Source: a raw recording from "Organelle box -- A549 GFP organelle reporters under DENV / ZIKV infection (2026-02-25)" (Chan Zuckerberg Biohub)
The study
Live A549 human lung adenocarcinoma cells, each well carrying one GFP-tagged organelle marker (EDC4, MAP1LC3B, NCLN, ATP1B3 or GOLGA2), were imaged in 3D every 6 h on a spinning-disk confocal in two uninfected wells, a Dengue-virus well and a Zika-virus well.

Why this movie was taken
It is one uninfected control field (well B4) of the ATP1B3 set, which has 17 control, 9 Dengue and 9 Zika fields. Nobody chose it for what it shows. Left: GFP-tagged ATP1B3, a plasma membrane marker, as a maximum projection that may not span the cells' whole depth (gamma 0.7, reduced in size, fixed contrast; the brightest parts can saturate). Right: label-free phase of the same field, one plane, reconstructed from brightfield. There are only 4 frames, at 0, 6, 12 and 18 h after the first; cells can move, divide or detach unseen between them. Scale 0.352 µm per pixel. No virus was added to this well, and no channel reports infection. Bleaching, drift and focus are uncorrected. Fields of one well may overlap and are not independent replicates.

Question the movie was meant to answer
Without virus, what do the cells and their ATP1B3 signal look like over 18 h, and what, if anything, changes, as a baseline for the infected wells?

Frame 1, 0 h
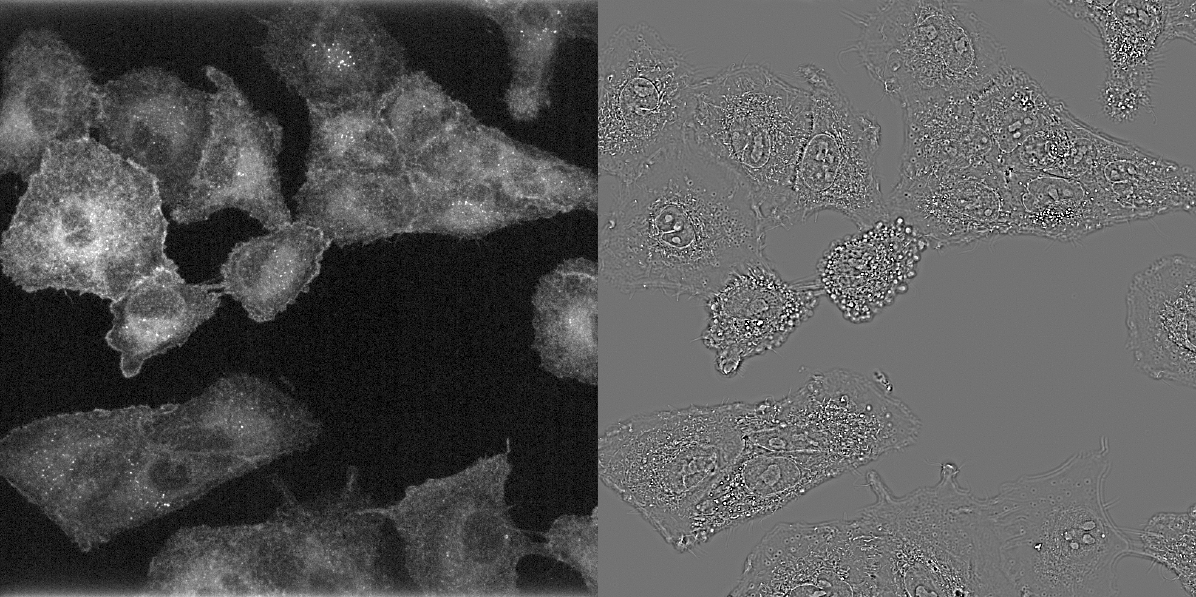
These A549 cells, an epithelial lung adenocarcinoma line, are growing as a subconfluent layer of small islands with bare substrate between them. ATP1B3 is the β3 subunit of the Na,K-ATPase. From other work, β subunits help the catalytic α subunit fold in the ER and reach the surface, where the pump exports three Na⁺ for two K⁺ per ATP, sustaining the membrane potential and cell volume. Dengue and Zika viruses remodel the ER that makes such proteins, so this virus-free well shows how much the marker and cells vary anyway.

At this point most cells are well spread and look viable, with intact nuclei and distinct nucleoli in phase. ATP1B3 traces ruffled free edges, thin protrusions and some cell-cell borders, while the broad haze over cell bodies probably combines upper and lower membrane with internal pools. Bright puncta, often near nuclei, may be endosomes, lysosomes or secretory carriers. Expression already differs, with one large cell far brighter than its neighbours.

Two compact, granule-packed cells are joined by a thin strand. They could be recent daughters or stressed, retracting cells; one frame cannot decide, but without added virus, such granularity cannot by itself signify infection.

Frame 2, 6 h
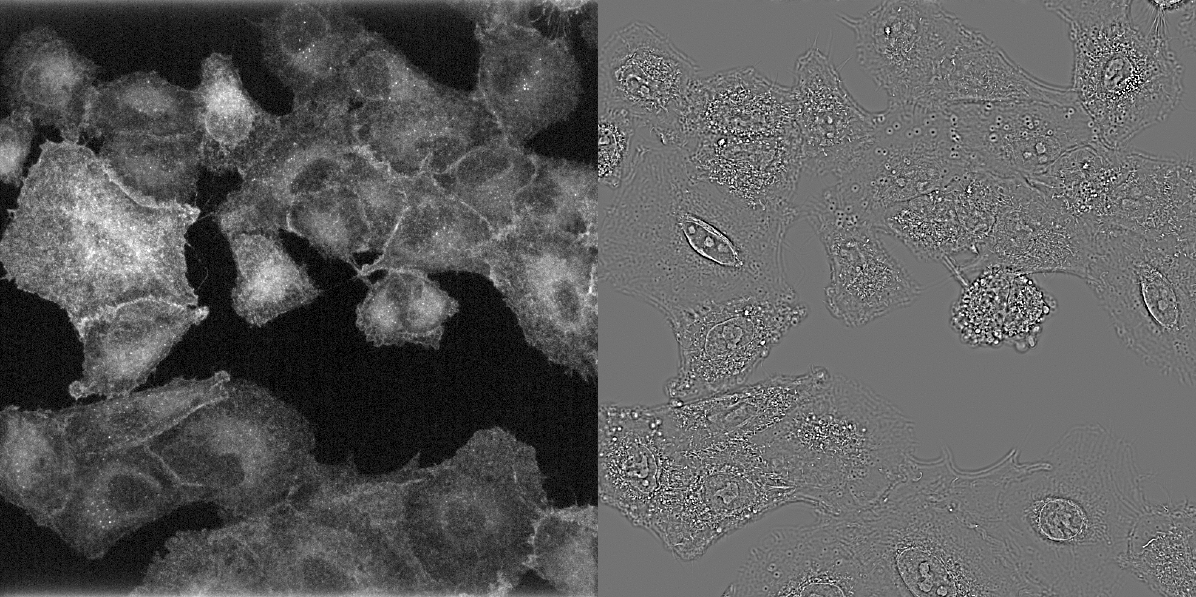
The cells are migrating, spreading and closing ranks: they cover about 72% of the field, up from 58%, the upper island now reaches its neighbours on both sides, and the gap between the two lower groups has narrowed to contact. ATP1B3 now traces several sharper lines between island cells. Where two membranes stand side by side they add signal in projection, so new pump synthesis need not be invoked. The related β1 and β2 subunits act as adhesion molecules [PMC9322774]; whether β3 does so here is untested.

The very bright cell has spread further and remains the brightest. Both compact cells may have flattened: a less granular cell lies where each stood, which favours a reversible state over dying. A granule-packed, rounded cell or pair now hangs from the island by thin strands; its two ATP1B3-rich lobes could be recent daughters or a binucleate cell. It may be the upper compact cell, moved about 45 µm, or a newly rounded one; 6 h is too long to tell.

At the upper right margin another cell, cut by the field edge, has rounded up on ATP1B3-positive retraction fibres, and a flat cell at lower right has a round nucleus with thread-like texture, possibly early chromosome condensation. Uninfected cells thus round up and change granularity too.

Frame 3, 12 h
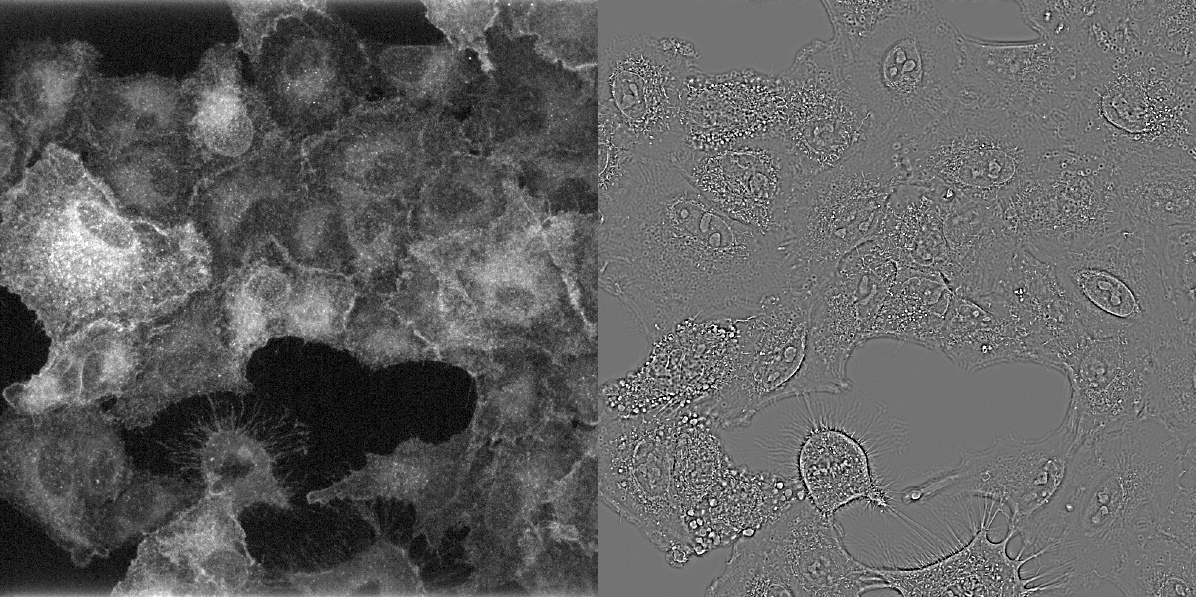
The sheet is closing over bare substrate while single cells withdraw from it. Cells now cover about 84% of the field, with roughly 36 recognisable nuclei against 30 at 6 h. Island cells border a smaller central gap, whose smooth, concave margin suggests tension in edge actin, as at concave gaps in other epithelia [PMC12527913]. The suspended granular cell or pair is gone; two ATP1B3-rich cell bodies, each apparently nucleated, lie flat at that margin. They may be the same cells respread, or include the neighbouring bright cell.

Below, a cell has rounded up, leaving radial ATP1B3-positive retraction fibres, membrane tethers still fixed to its old adhesions. Its refractile outline and a central band that excludes ATP1B3 probably mean mitosis, with chromosomes displacing membranes. The fibres alone cannot decide, since interphase cells losing adhesion leave them too [PMC10165398]. A nearby cell with arched, fibre-trailing edges has also pulled back, partly reopening the lower layer joined at 6 h. Beneath the brightest cell, where one nucleated cell lay flat at 6 h, a straight ATP1B3 line now separates two dark, nucleus-like areas, probably recent daughters.

The brightest cell's ATP1B3 peaks beside its nucleus, through thickness or an internal pool, but it was already centrally concentrated at 0 h. Those probable daughters and the lower-left cells carry coarse vesicles, so vesiculation too belongs to the virus-free baseline.

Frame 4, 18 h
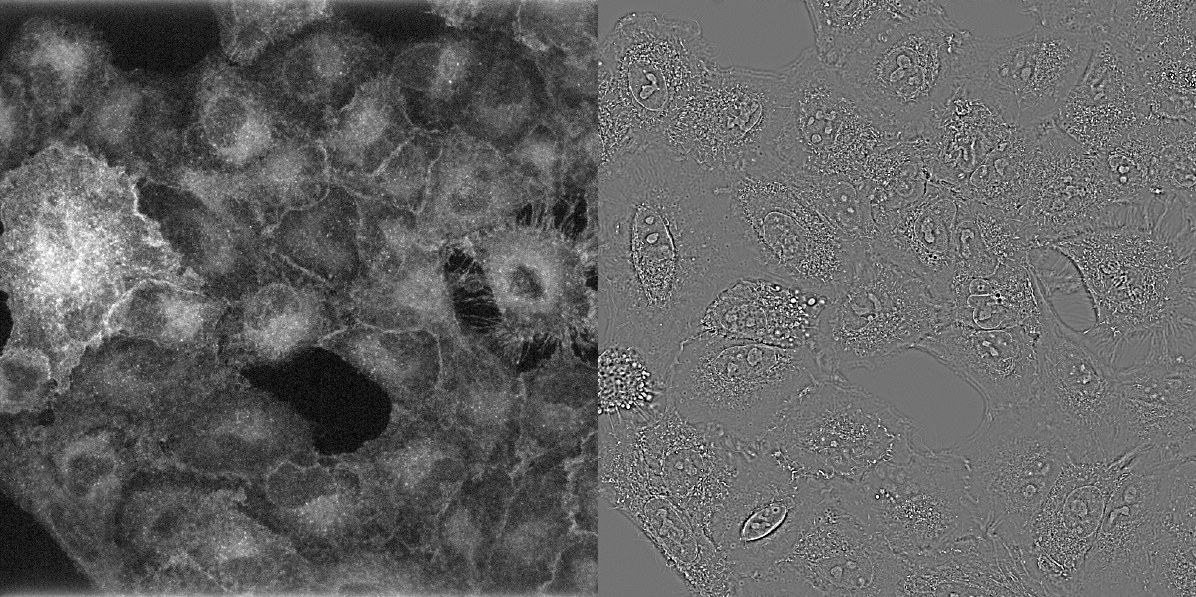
The cells have nearly sealed the interior of the sheet, probably by spreading and crawling inward: they cover about 94% of the field, the central opening has shrunk from roughly 85 to 50 µm in its longest dimension, losing more than half its area, and the gap below it is covered. Thin ATP1B3-lined borders separate more neighbours, consistent with maturing contacts.

The rounded cell and its retraction fibres are gone, and flat, nucleated cells occupy its place. It may have divided or simply respread; no daughter pair can be assigned. Near the right edge, another cell has now pulled away from its neighbours, leaving radial ATP1B3-positive fibres. A bright cell near this position had a crisp nuclear outline and nucleoli at 12 h; here the centre excludes ATP1B3 and shows only coiled, thread-like texture. If it is the same cell, early mitosis is favoured, though its still granular, incompletely rounded body leaves other retraction possible.

The brightest cell stays brightest, at about twice the typical cell, arguing for stable cell-to-cell expression differences. Coarse vesicles now fill a mid-left cell and a rounded one at the edge, while the lower-left cells look finer. Without virus, then, the sheet fills in while individual cells round, retract and vesiculate, with no obvious field-wide ATP1B3 redistribution.

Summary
ATP1B3, the Na,K-ATPase β3 subunit, helps the catalytic subunit reach the surface, where the pump sustains ion gradients and cell volume. At 0 h the A549 cells form separate islands covering about 58% of the field, and ATP1B3 marks ruffled free edges, some contacts, a broad membrane haze and puncta. By 6 h the cells have spread and migrated until the islands touch (72%), sharper ATP1B3 lines separate neighbours, and a cell at the field edge has rounded up on ATP1B3-positive fibres. By 12 h (84%) many more cells occupy the field; division and immigration probably both contribute, and one probable daughter pair lies under the brightest cell. The sheet surrounds a smooth-edged gap, while one cell rounds up, probably for mitosis, and another retracts, both leaving ATP1B3-positive fibres. By 18 h (94%) flat cells cover the rounding site, and the gap has shrunk from roughly 85 to 50 µm across. Another cell, possibly entering mitosis, is now pulling away from its neighbours near the right edge. Recognisable nuclei rise from about 22 to about 40. Locally, then, cells keep detaching and vesiculating while the sheet as a whole fills in. One cell remains brightest throughout, at about twice the typical signal, probably because its expression is stably high.

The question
The movie answers the question partly. Without virus, most cells stay flat and nucleated, and the layer becomes denser (0 to 18 h). ATP1B3 stays at edges, contacts and cell bodies with no obvious field-wide redistribution: the typical signal over cells varies by only about 6%, although contact lines become more extensive. The brightest cell's central concentration is present from the start. Compact or granule-packed cells and coarse vesicles (all times) and rounding or retraction (6, 12 and 18 h) all occur, so none alone would indicate infection. Three other control fields, one from this well and two from the second uninfected well, also fill in; granule-packed cells occur in this and the second well, and the second-well fields contain rounded cells with fibres. One field at 6 h intervals cannot give their frequencies, prove division or death, or separate intensity changes from bleaching, focus and crowding. Comparison with infected wells requires all control fields, matched for density.

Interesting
First, ATP1B3-positive membrane remains on retraction fibres around rounded or retracting cells at 6, 12 and 18 h. In other work such fibres guide spindle position and keep a memory of the interphase shape [PMC7614879]; here they might do so or leave membrane behind. Their presence is clear, their function a guess. Imaging every few minutes with DNA and integrin markers would separate mitosis from stress and show each fibre's fate.

Second, the brightest cell's nucleus looks oval at 0 h, narrow and lens-shaped at 6 h, broader at 12 h and elongated again at 18 h. Other flat cells show similar lens-shaped nuclei at 6, 12 and 18 h. Reversible squeezing by actin as the cell spreads is possible, but tilt or focal plane could mimic it. I am moderately sure of the shape change, not its cause. Nuclear 3D imaging with actin or myosin inhibition would test it.

Third, coarse vesicles fill some cells while their neighbours stay fine-grained. They could be lipid droplets, lysosomes, macropinosomes or surfactant-storing lamellar bodies. The heterogeneity is clear, the identity unknown. Lipid dye, LysoTracker and dextran uptake would distinguish most of these, with electron microscopy for lamellar bodies.

